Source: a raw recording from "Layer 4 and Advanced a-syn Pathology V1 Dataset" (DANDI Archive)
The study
Alpha-synuclein preformed fibrils, which seed Lewy-like aggregates, were injected into mouse primary visual cortex (V1). Neuronal calcium was then imaged in vivo, in layer 4 at 3-6 months (Scnn1a-Cre:GCaMP8s mice) and at an advanced stage in older Thy1-jRGECO1a mice.

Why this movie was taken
It is one of many runs collected to follow V1 activity, here 11 months after injection in a live Thy1-jRGECO1a mouse; the file does not say whether it got fibrils or was a control. The run is labelled DG, read as drifting gratings; stimulus times are not stored. Two-photon imaging shows jRGECO1a, a red calcium indicator in excitatory neurons that brightens when they fire; it does not label aggregates. Left: fluorescence. Right: rise above baseline (dF/F against each pixel's 30th percentile), black 0% to white +51%; fine speckle is noise, embossed edges are tissue motion. The clip is an excerpt (raw frames 650-1249 of 1500, 10 Hz), 4 averaged per frame, so about 0.4 s apart, 0-59.6 s on the clip's own clock. Frames were rigidly aligned and smoothed in time and space, so brief events are blurred. Scale not recorded; orientation may be rotated or mirrored.

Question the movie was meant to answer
Which cells, if any, change in calcium signal during the run, when, and are changes isolated or shared across the field?

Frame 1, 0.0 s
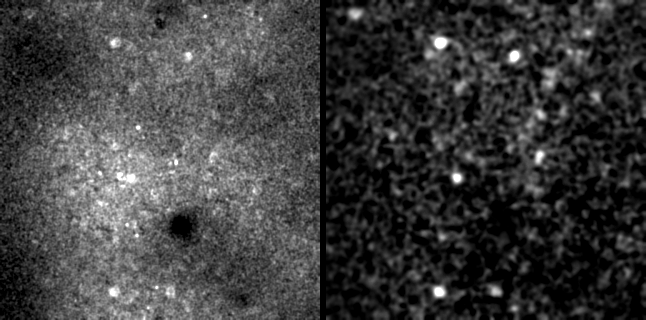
Excitatory neurons of the primary visual cortex fill this field, carrying jRGECO1a in their cell bodies and in the dense mesh of dendrites and axons (neuropil) that gives the diffuse glow. When a neuron fires, voltage-gated channels admit calcium and the indicator brightens. Once firing stops, it lost half its signal in 0.11-0.18 s in other Thy1-jRGECO1a mice (PMC6181368), so a signal lasting well over a second in these averaged frames implies continued spiking. In healthy V1, many such cells fire for particular edge orientations and directions, so drifting gratings should recruit different subsets in turn. Alpha-synuclein aggregates could disturb this by damaging synapses or shifting excitability, but this animal's treatment is unknown.

At this moment a sparse set of cells is active within a modestly raised network. Four compact, soma-sized sources, two in one part of the field and two well apart, stand strongly above their own baselines, a fifth is nearly as strong, and a handful of others are weakly raised. The neuropil is about 6% above its baseline across the field, most in the upper part, so shared activity accompanies these cells as the excerpt opens, though no stimulus can be assigned. Several tiny bright puncta show no matching rise. They may be indicator trapped in lysosomes, which jRGECO1a forms as weakly responsive puncta in mouse V1 (PMC4846379), or lipofuscin in an old brain. The round dark gap is probably a blood vessel cut across, which lacks indicator.

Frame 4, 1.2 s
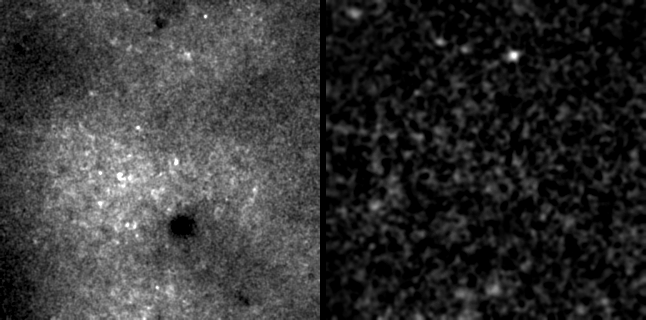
The active cells are falling silent, and calcium is being cleared from their cytoplasm faster than new spikes bring it in. The strong cells do not go together. The one beside the cluster of persistent puncta has nearly faded by 0.4 s, the isolated one far from the others has lost half its rise by 0.8 s and is gone by 1.2 s, and one of the neighbouring pair dwindles to a trace by 1.2 s. Its partner is dimmer but still clearly raised, so it probably fired harder, or later, than the rest; the display clips high values, so these cannot be separated.

The weakly raised cells subside too, the neuropil falls across the field from about 6% to 2% above baseline, and no new cell rises convincingly. This shared decline suggests that a sparse bout of network activity has ended, perhaps as a grating switched off, though a spontaneous bout would look the same. The tiny puncta stay bright while the cell beside them fades, supporting the view that they are not signalling activity.

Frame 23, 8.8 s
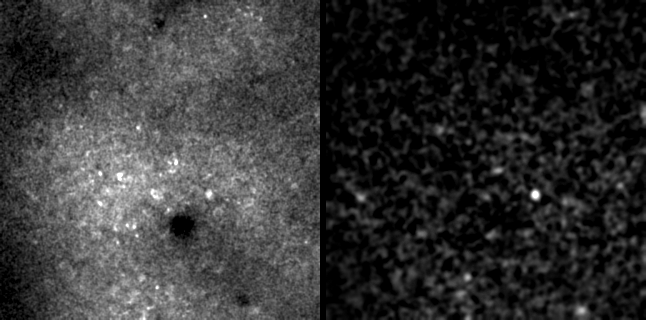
Excitatory neurons keep firing in small, changing subsets, while the neuropil rises and falls around them. At 1.6-2.0 s a new subset lights up together, including a lower-edge cell, a cell at the outer margin of the puncta-rich region and, once more, the cell among the puncta, as the neuropil brightens across the field. By 2.4 s the last strong cell of the opening group is back near baseline. Two widely separated cells are raised at 4.8 s, then a close pair and a remote cell at 6.0-6.4 s, when the margin cell also rises again. Now one soma near the vessel stands out; it rose at 8.0 s and has stayed raised, so it is probably still spiking.

This turnover weakens my earlier idea that a network bout had ended; the opening decline was one step in ongoing sparse firing. Different tuning to successive gratings could produce it, as could spontaneous activity.

The shared changes are a dip of the whole field to about 3% below baseline at 3.2 s, which recovers first in the upper field, and a rise of 4-5% at 5.6 s. The tissue's fine pattern is unchanged through the dip, so a common drop in neuropil calcium explains it better than brain movement.

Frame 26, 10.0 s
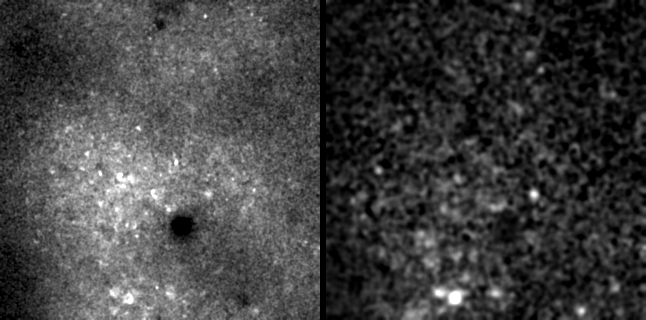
Activity shifts from isolated cells to a local group of excitatory neurons firing together. A small group of somata at the lower edge of the field begins to rise at 9.6 s. By 10.0 s two adjacent cells are strongly raised, with a weaker third nearby, and the neuropil brightens too, by about 13% in the lower field and 8% over the whole field. Neuropil calcium comes from many dendrites and axons, so this probably reflects shared input that reaches most of the field and is strongest around the group, perhaps at a grating's onset. Stray light from a screen is unlikely, because the rise differs between regions and single cells stand out from it. The pattern of cell bodies and puncta holds, so a focal shift is not needed.

Other cells follow their own timing. One remote cell is clearest at 9.2-9.6 s and then fades, while the soma near the vessel stays high through 9.6 s before dimming. That plateau, now more than a second long, suggests repeated spiking, although display clipping may hide some decline.

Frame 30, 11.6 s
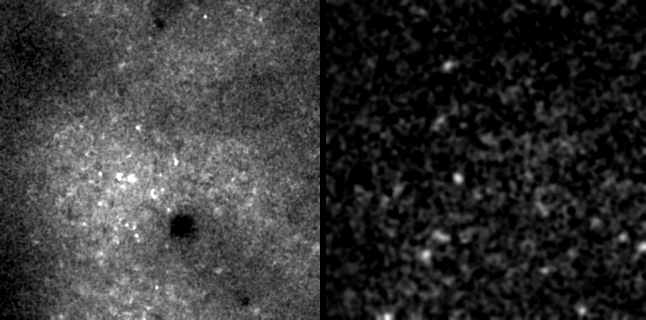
The local group's shared activity ends, and firing passes to other excitatory neurons. The lower-edge pair stays strong through 10.4 s, weakens from 10.8 s and is near baseline by 11.6 s, as calcium clearance overtakes entry. The neuropil glow subsides over the same second, from about 8% to 2-3% above baseline, consistent with a drop in shared input.

Other cells rise as the pair declines. A compact source among the persistent puncta brightens at 10.4 s, stays high through 11.2 s, then dims; a cell between it and the lower edge peaks at 10.4-10.8 s, and that cell's immediate neighbour peaks later, at 11.2-11.6 s. The cell at the puncta-rich region's outer margin also rises at 10.4 s, its third rise after those near 2 and 6 s. Such staggered timing probably reflects different tuning or spontaneous firing, rather than one synchronous burst.

The source among the puncta coincides with a bright body in the fluorescence while its equally bright neighbour stays flat in dF/F, so I should not treat every persistent bright spot as inactive.

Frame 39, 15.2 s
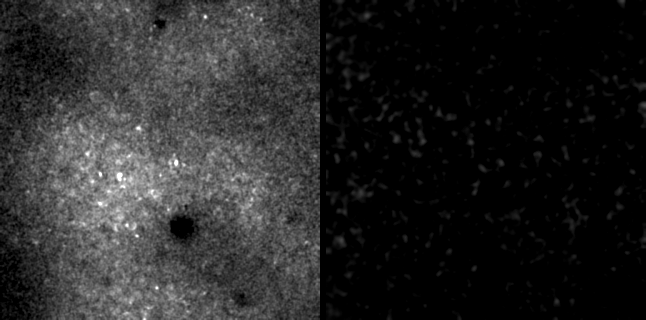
Excitatory neurons hand activity to a new, more widespread subset, then nearly the whole field falls below baseline. The old group is mostly quiet by 12.0 s. The bright body among the puncta dims in fluorescence as its dF/F falls, so its brightness was largely calcium.

New sources appear at 12.8 s, and by 13.6 s a strong soma-sized one below the puncta and several near the lower and side edges are raised together while the neuropil reaches about 5% above baseline, suggesting shared input. Others join at 14.0-14.4 s, including the cell at the puncta's outer margin for a fourth time, as the strong source fades to a thin streak, possibly a dendrite still holding calcium.

From 14.4 s the neuropil drops by about 10%, to 6% below baseline at 15.2 s, and no cell stands out. The pattern of cell bodies, puncta and dark gaps stays the same, and the persistent puncta do not dim with the glow as they would in defocused tissue. A shared loss of neuropil calcium, as local axons and dendrites fall quiet together, is therefore the best explanation, although slight movement cannot be excluded.

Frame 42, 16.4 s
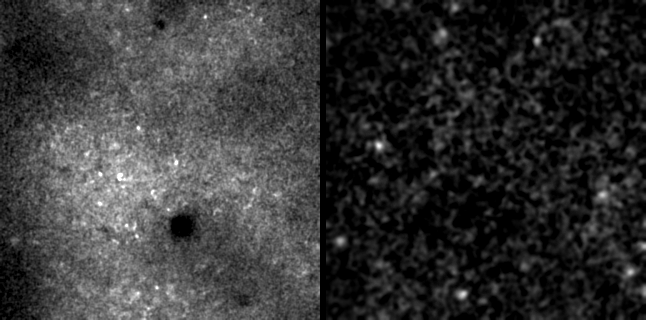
Excitatory neurons re-emerge from the field-wide low as a scattered subset, joining one after another. The low deepens to about 7% below baseline at 15.6 s, yet a soma-sized source near the side edge next to the puncta-rich region rises then and stays raised through 16.4 s. Its rise against the general fall probably reflects real calcium entry, and shows that the network was not wholly silent.

A cell near the lower edge follows at 16.0 s as the neuropil begins to recover. By 16.4 s a compact source beside the puncta-rich region, two on the opposite side of the field and weaker ones far above the vessel have joined, and the neuropil is back to about 3% above baseline. The recovery, roughly 10% in 0.8 s, is shared by the whole field while the tissue's fine pattern stays constant, so common input returning to the local network is more likely than a moving focal plane. This could reach differently tuned cells at a grating's onset, though a spontaneous wave of activity would do the same.

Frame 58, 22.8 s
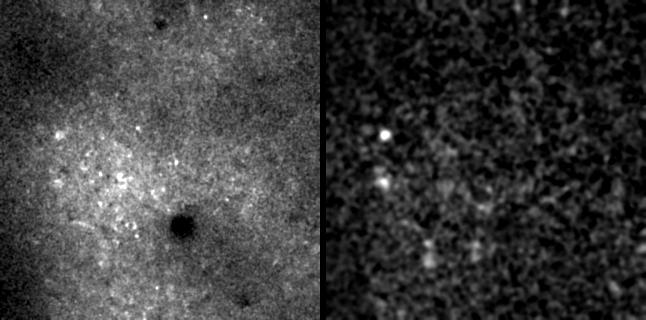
Excitatory neurons now show a rhythm, with activity returning about every 4 s, most strongly in and around the puncta-rich region. The cell at that region's outer margin has risen near 2, 6, 10, 14 and 18 s and again at 22.0 s, and the neuropil has peaked near 1.6, 5.6, 10.0, 13.6, 18.8 and 22.8 s. Such regular returns fit repeated presentation of gratings better than spontaneous firing; in other mouse V1 recordings neuropil follows gratings more reliably than single cells do (PMC5519560).

Other cells join some cycles only. The 16.4 s subset has faded by 17.6 s. The neuropil falls at 19.6 s while a cell cut by the side edge is strongly raised, one in the puncta-rich region fires at 20.0-20.4 s, and the cell below the puncta at 20.8-21.2 s. Another within the puncta-rich region is intense at 21.6-22.0 s and near baseline by 22.8 s.

Now two different cells at the region's margin are strongly raised, with weaker sources below and a neuropil glow of about 6%. A thin curved process brightens with them by nearly 20%, probably a dendrite filling with calcium.

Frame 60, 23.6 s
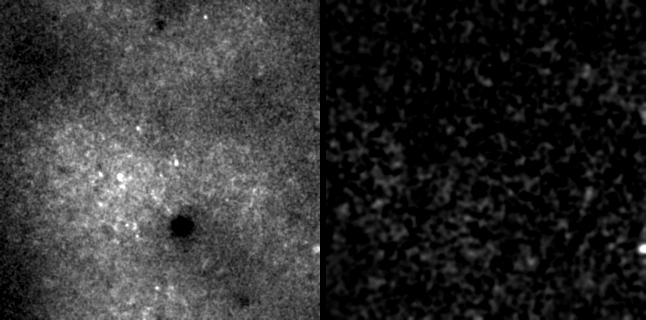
The excitatory neurons around the puncta-rich region fall back to baseline together, leaving one source at the side edge strongly raised. The two strong cells lose about a third of their signal by 23.2 s and nearly all of it by 23.6 s, a pace that fits firing that ended within this interval. The weaker sources below them and the neuropil decline as well, from about 6% above baseline to baseline, as expected if shared input had dropped.

The thin curved process fades over the same two frames. A dendrite of an active cell would lose its calcium on this timescale, and the surrounding pattern of cell bodies and persistent puncta stays the same, so calcium clearance accounts for the whole change without axial movement.

The edge source is faintly raised at 22.8 s, strong by 23.2 s and still strong now, in fluorescence as well. It is the body that stood out at the same edge around 19.6 s, and lies across the field from the source that rose at 15.6 s. Its independent timing suggests a cell firing on its own, although it is cut by the border of the field, so part of it may move in and out of view.

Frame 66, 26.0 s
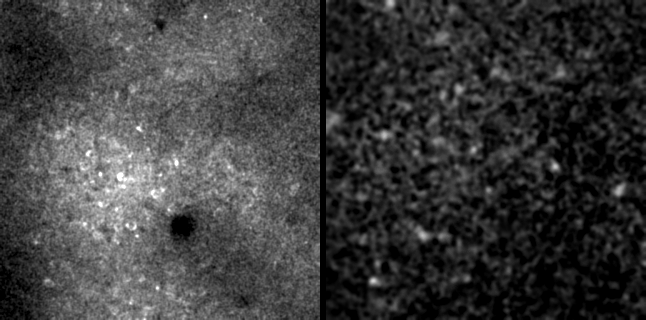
Excitatory neurons come out of a shallow field-wide low as a scattered, staggered subset. The neuropil stays at or just below baseline until 24.8 s, when a cell far below the puncta-rich region starts to rise; it is strong at 25.2-25.6 s and weaker now. A cell at the side edge opposite the persistent source is clear by 25.2 s, and a close pair above the puncta peaks at 25.6 s. As these fade, others stand out, including one near the side edge. Such turnover probably reflects separate short bursts.

Neuropil brightens from 25.2 s to about 5% above baseline, mostly in the upper field and around the puncta, probably from shared input returning on the 4 s rhythm. The tissue's fine pattern does not change with it.

The persistent edge source stays strong until 24.8 s, is halved at 25.2 s and is nearly gone by 25.6 s. That decline has the same pace as the other cells' and needs no movement, so a sustained burst ending is a reasonable reading; because the body is cut by the field's border, a small sideways movement remains possible.

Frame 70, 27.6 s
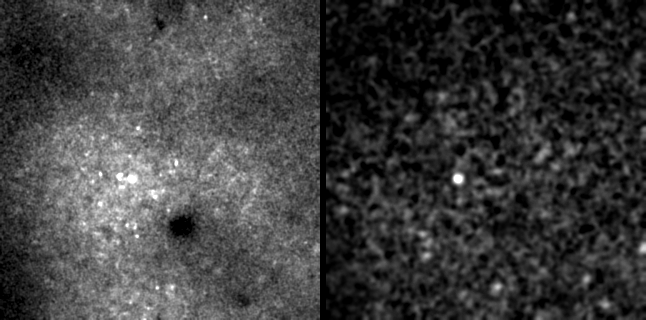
One excitatory neuron among the persistent puncta now fires strongly on top of a broad rise in neuropil calcium. It climbs slowly from 26.4 s and is intense by 27.6 s in both fluorescence and dF/F. Its bright immediate neighbour barely changes, which favours calcium entry during a spike burst over tissue movement. It is the body that lit up at 0.0, 1.6 and 10.4 s, so this cell fires repeatedly; the cell that fired at 21.6 s is a different one nearby.

The neuropil holds about 7% above baseline from 26.4 s, a plateau rather than the brief peak seen in earlier cycles, strongest first in the upper field and now on the side beyond the vessel. Sustained shared input would explain it, and the fine pattern of the tissue stays the same.

Around the intense cell the turnover continues. The cell near the side edge and one on the opposite side are raised at 26.4 s, then fade. A cell beyond the vessel from the lower edge takes over, strong at 26.8-27.2 s and weak now, while a source at the upper edge follows a similar course. The edge source that had faded by 25.6 s is raised again from 27.2 s, at the same place.

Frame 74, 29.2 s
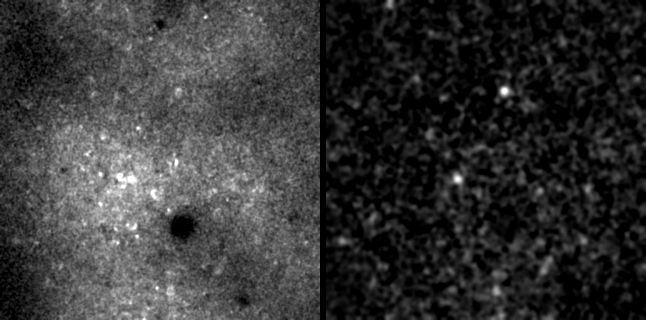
The excitatory neuron among the persistent puncta keeps firing, then begins to clear its calcium. It stays intense from 27.6 through 28.8 s, much longer than the indicator's decay, so spikes probably kept replenishing calcium, although clipping hides its true course. By 29.2 s it is weaker but still raised, while its bright neighbour persists in fluorescence, favouring falling calcium over movement.

Meanwhile the neuropil stays about 7% above baseline, and 11% in the lower field, through 28.4 s, with two sources near the lower edge raised at 28.0 s, as expected if local dendrites and axons received shared input. This plateau ends by 29.2 s, when the glow has fallen to about 3%, as the sustained cell weakens.

A soma far above the vessel takes over, faint at 28.4 s, clear at 28.8 s and strong by 29.2 s in both fluorescence and dF/F. It appears as a ring, as a neuron does when indicator fills the cytoplasm around a dark nucleus. A new burst is the likely cause, because the tissue's wider pattern does not change while it rises.

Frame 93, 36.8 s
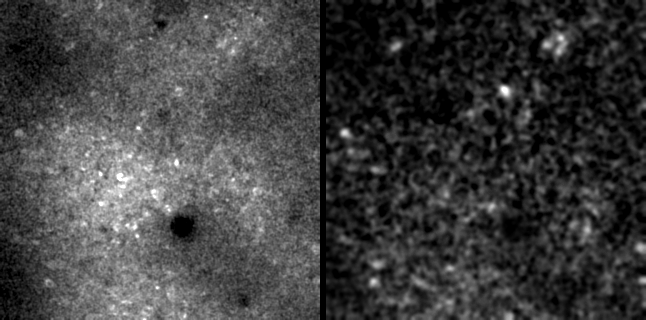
Excitatory neurons let activity dwindle through two shallow field-wide lows, then a scattered subset rises with the neuropil. The sustained cell among the puncta is back at baseline by 30.4 s while its bright neighbour persists in fluorescence, supporting calcium clearance after firing stopped.

Small subsets then take turns. The cell at the outer margin of the puncta-rich region is raised at 30.4 s, lost at 31.6-32.8 s, strong at 34.4-35.2 s and weak at 35.6 s, keeping close to its 4 s rhythm. The edge source is strong at 31.6-32.4 s.

The field falls about 2% below baseline at both 32.8 and 35.6 s. By 36.8 s it is nearly 7% above, with a compact cluster far from the vessel, several scattered somata and the lower-field neuropil raised. Shared input, perhaps a grating, could do this. Unlike in earlier swings, the fine pattern of cell bodies also changes, from about 34.8 s onward, so the focal plane has probably shifted slightly and may exaggerate some of the new sources. The soma above the vessel returns exactly where it stood at 29.2 s, probably through renewed firing.

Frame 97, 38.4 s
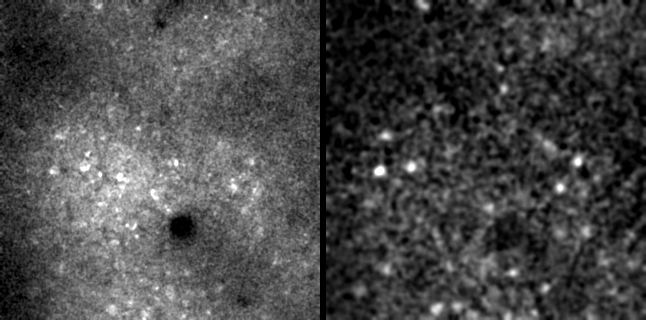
Excitatory neurons reach their broadest shared activity so far, with the neuropil rising to about 10% above baseline by 38.4 s and cells joining on both sides of the puncta-rich region in staggered order. Two lower-edge cells are intense from 37.2 s. The compact cluster far from the vessel dwindles, and the soma above the vessel stays strong through 38.0 s, then declines as calcium clearance overtakes entry.

Two cells on the side opposite the puncta are clear at 37.6 s. One stays raised while the other fades, and a third between them and the vessel becomes strong by 38.4 s. At the puncta-rich region's outer margin, the rhythmic cell is moderately raised at 37.6 s and intense from 38.0 s, on its 4 s schedule; two close neighbours follow, clearest at 38.4 s in fluorescence as well. Shared input reaching differently tuned cells, probably during a grating, would give this sequence.

The most prominent persistent puncta remain, but the finer pattern of cell bodies has settled into a new form since about 37 s. A small focal shift has therefore probably brought some bodies into view, though it cannot explain why the cells rise at different times.

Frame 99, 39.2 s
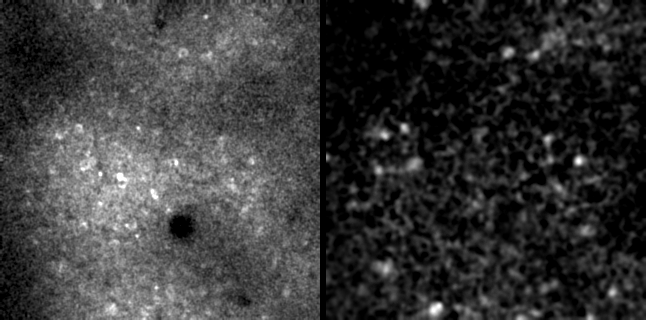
Excitatory neurons on both sides of the puncta-rich region begin to lose their shared activity, and the neuropil falls across most of the field, from about 8% to 4% above baseline in one step. The three cells at the puncta-rich margin are still strong at 38.8 s, then lose between a quarter and almost half of their signal together by 39.2 s. The cell nearer the vessel on the opposite side is roughly halved over the same step. Calcium clearance after a shared burst fits, perhaps as a grating ended.

Fresh sources appear meanwhile: a cell at the puncta-rich region's upper margin and ring-like somata in the upper field become visible, so firing moves on rather than stopping. The tissue's fine pattern stays as it has been since about 37 s, so this fall does not need further axial movement.

One cell on the side opposite the puncta and one at the lower edge stay strongly raised, so their calcium is sustained separately from the shared input, probably by continued spiking.

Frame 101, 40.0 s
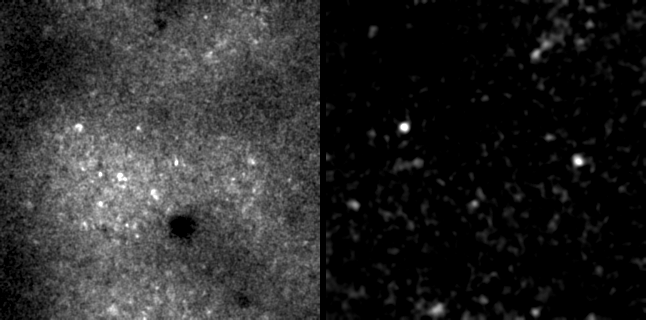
Excitatory neurons and neuropil sink into a deeper field-wide low, about 4% below baseline, while one cell at the upper margin of the puncta-rich region rises against it. That cell is only moderately raised at 39.2 s, then intense at 39.6 and 40.0 s in both dF/F and fluorescence. A new spike burst explains this best, since its immediate neighbour fades at the same time.

The cell on the opposite side remains strong, making it raised since 37.6 s, probably through repeated spiking. The lower-edge source weakens with the neuropil, so I gave its sustained calcium too much credit.

The neuropil has dropped by some 14% in 1.6 s from its 38.4 s peak. The vessel's dark profile keeps its width, the persistent puncta keep their contrast and the fine pattern of the tissue is unchanged, so a common loss of neuropil calcium after the strong shared burst is more likely than axial movement. As at 15.6 s, the network undershoots its own baseline.

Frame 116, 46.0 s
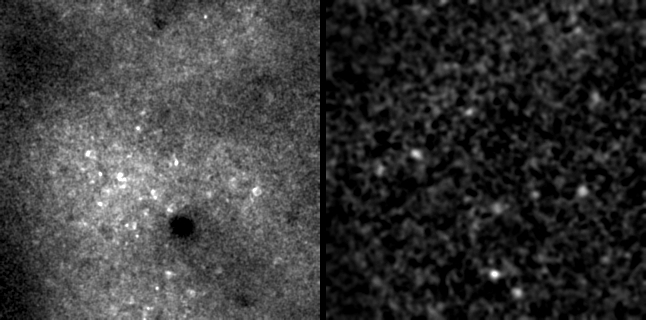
Excitatory neurons leave the low by handing activity to scattered single cells, and one cell between the vessel and the lower edge fires most persistently. The cell at the upper puncta margin is back at baseline by 40.8 s and the long-raised opposite cell by about 42.0 s, as expected once calcium clearance overtakes entry.

The cell below the vessel is strong at 42.0 s, nearly lost at 43.2 s, then strong from 44.0 through 46.0 s in fluorescence as well. It returns while the neuropil is still about 3% below baseline, which favours a renewed burst. A mid-field source stays raised from 43.2 s, while its close neighbour fades by 44.0 s. The cell on the side opposite the puncta that had risen briefly at 37.6 s fires again from 44.8 s and is intense at 45.2-45.6 s.

The rhythmic cell at the outer puncta margin rises modestly at 42.0-42.8 s and again at 46.0 s, and the neuropil has a small peak at 42.4 s and is rising again now, to about 4%. The 4 s rhythm of shared input therefore continues, with weak responses in this stretch.

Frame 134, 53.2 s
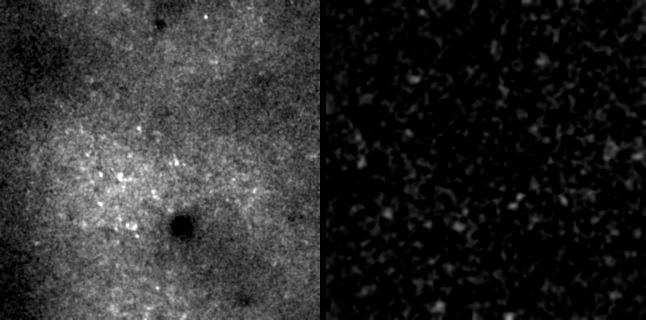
Excitatory neurons fire in two shared bouts close together, then activity passes to the upper field and nearly the whole field falls below baseline. At 46.4-46.8 s a tight group beside the vessel lights up with a cell in the puncta-rich region as the neuropil reaches 6% above baseline, while the persistent cell below the vessel fades. All fall by 47.2-47.6 s.

At 48.4-48.8 s the neuropil brightens again by about 6%, with a tight trio above the puncta, the same cell in the puncta-rich region and others on the opposite side and near the lower edge, probably from shared input. That cell stays raised at 49.6 s after the trio fades, so it fired again and for longer.

One upper-field cell appears at 50.4 s, at the place of one of the opening pair, and is still raised at 52.0 s. A close pair beside the upper dark gap is intense from 51.6 s, the stronger also bright in fluorescence, so local co-firing is plausible.

By 53.2 s all are near baseline and the neuropil is about 2% below it. Clearance after the bursts explains this; the tissue's fine pattern does not change.

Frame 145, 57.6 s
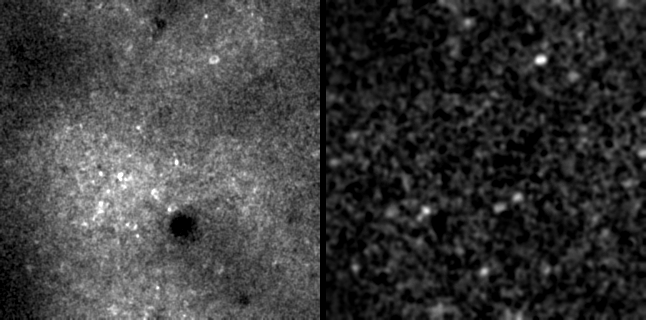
Excitatory neurons leave the low through small, staggered bursts, and then one upper-field cell fires strongly as the neuropil rises. An upper-edge cell and the rhythmic cell at the outer puncta margin are raised by 54.0 s. The second fades by 54.8 s, but the first holds through 55.2 s, probably through repeated spiking. On the opposite side, beyond the vessel, two neighbouring cells appear by 55.2 s, are strongest around 56.0 s and are back near baseline by 56.8 s, a pace that fits shared drive followed by calcium clearance.

The upper-field soma, little above noise at 56.8 s, is raised at 57.2 s and intense by 57.6 s as a bright ring around its dark nucleus. It is a different neuron from the soma above the vessel that rose at 29.2 and 36.8 s, which lies well away from it and stays quiet. Sources below the puncta and near the vessel join it as the neuropil climbs to about 5% above baseline, perhaps through shared input. The tissue's fine pattern is constant, so a returning focal plane is not needed to explain the rise.

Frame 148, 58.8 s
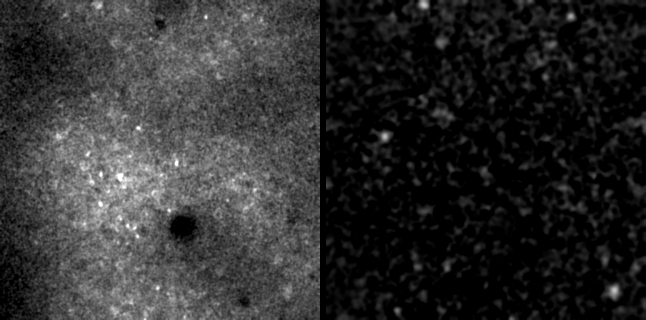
Excitatory neurons lose the previous subset in staggered order, and activity passes to a few cells at the margins as the neuropil sinks into a shallow field-wide low, from about 3% above baseline at 58.0 s to 1% below it now. The two sources near the vessel are almost gone by 58.0 s. The upper-field soma is much weaker by then and lost by 58.4 s or soon after, while the cell below the puncta stays strong through 58.0 s and leaves only a trace at 58.8 s. These separate declines, each within about a second, fit calcium clearance after bursts that ended at different times.

Against the fall, one cell at the outer upper margin of the puncta-rich region and another in a far lower corner rise by 58.4 s and hold, both with visible bodies in fluorescence; an upper-edge source joins at 58.8 s. The first is the cell that was intense at 22.8 s, so it is firing again. Fresh firing is the simplest reading for all three, because the pattern of cell bodies and dark gaps stays constant while they rise.

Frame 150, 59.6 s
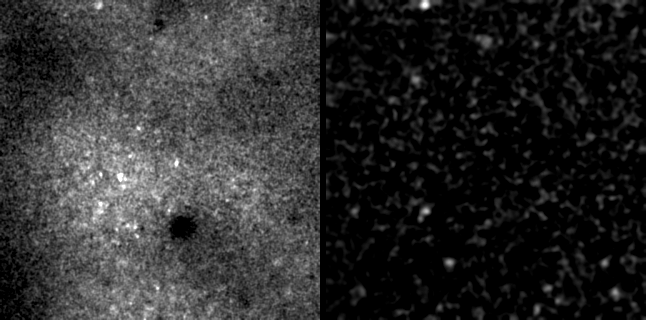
Excitatory neurons stay in the low as the excerpt ends, with a few cells still trading activity while the neuropil remains about 2% below baseline. The cell at the upper puncta margin fades to a trace by 59.2 s and is lost by 59.6 s, while the far-corner cell declines more slowly, a difference that fits calcium clearance after separate bursts. The upper-edge cell instead strengthens by 59.2 s and holds, bright in fluorescence too, so repeated spiking is likely. One upper-field source peaks at 59.2 s, and a cell between the vessel and the lower edge rises through 59.6 s, when a body below the puncta is also modestly raised. The last frame is noisier, so its weakest sources are uncertain.

Over the excerpt, cells mostly change briefly and in small subsets, while the neuropil rises and falls together across the field. A 4 s rhythm runs through both, most clearly in the cell at the outer puncta margin, and probably marks the gratings. The lows pass without a change in the tissue's fine pattern, so they are probably neuronal; only the period around 35-37 s carries a lasting shift of the focal plane. No role can be assigned to alpha-synuclein.

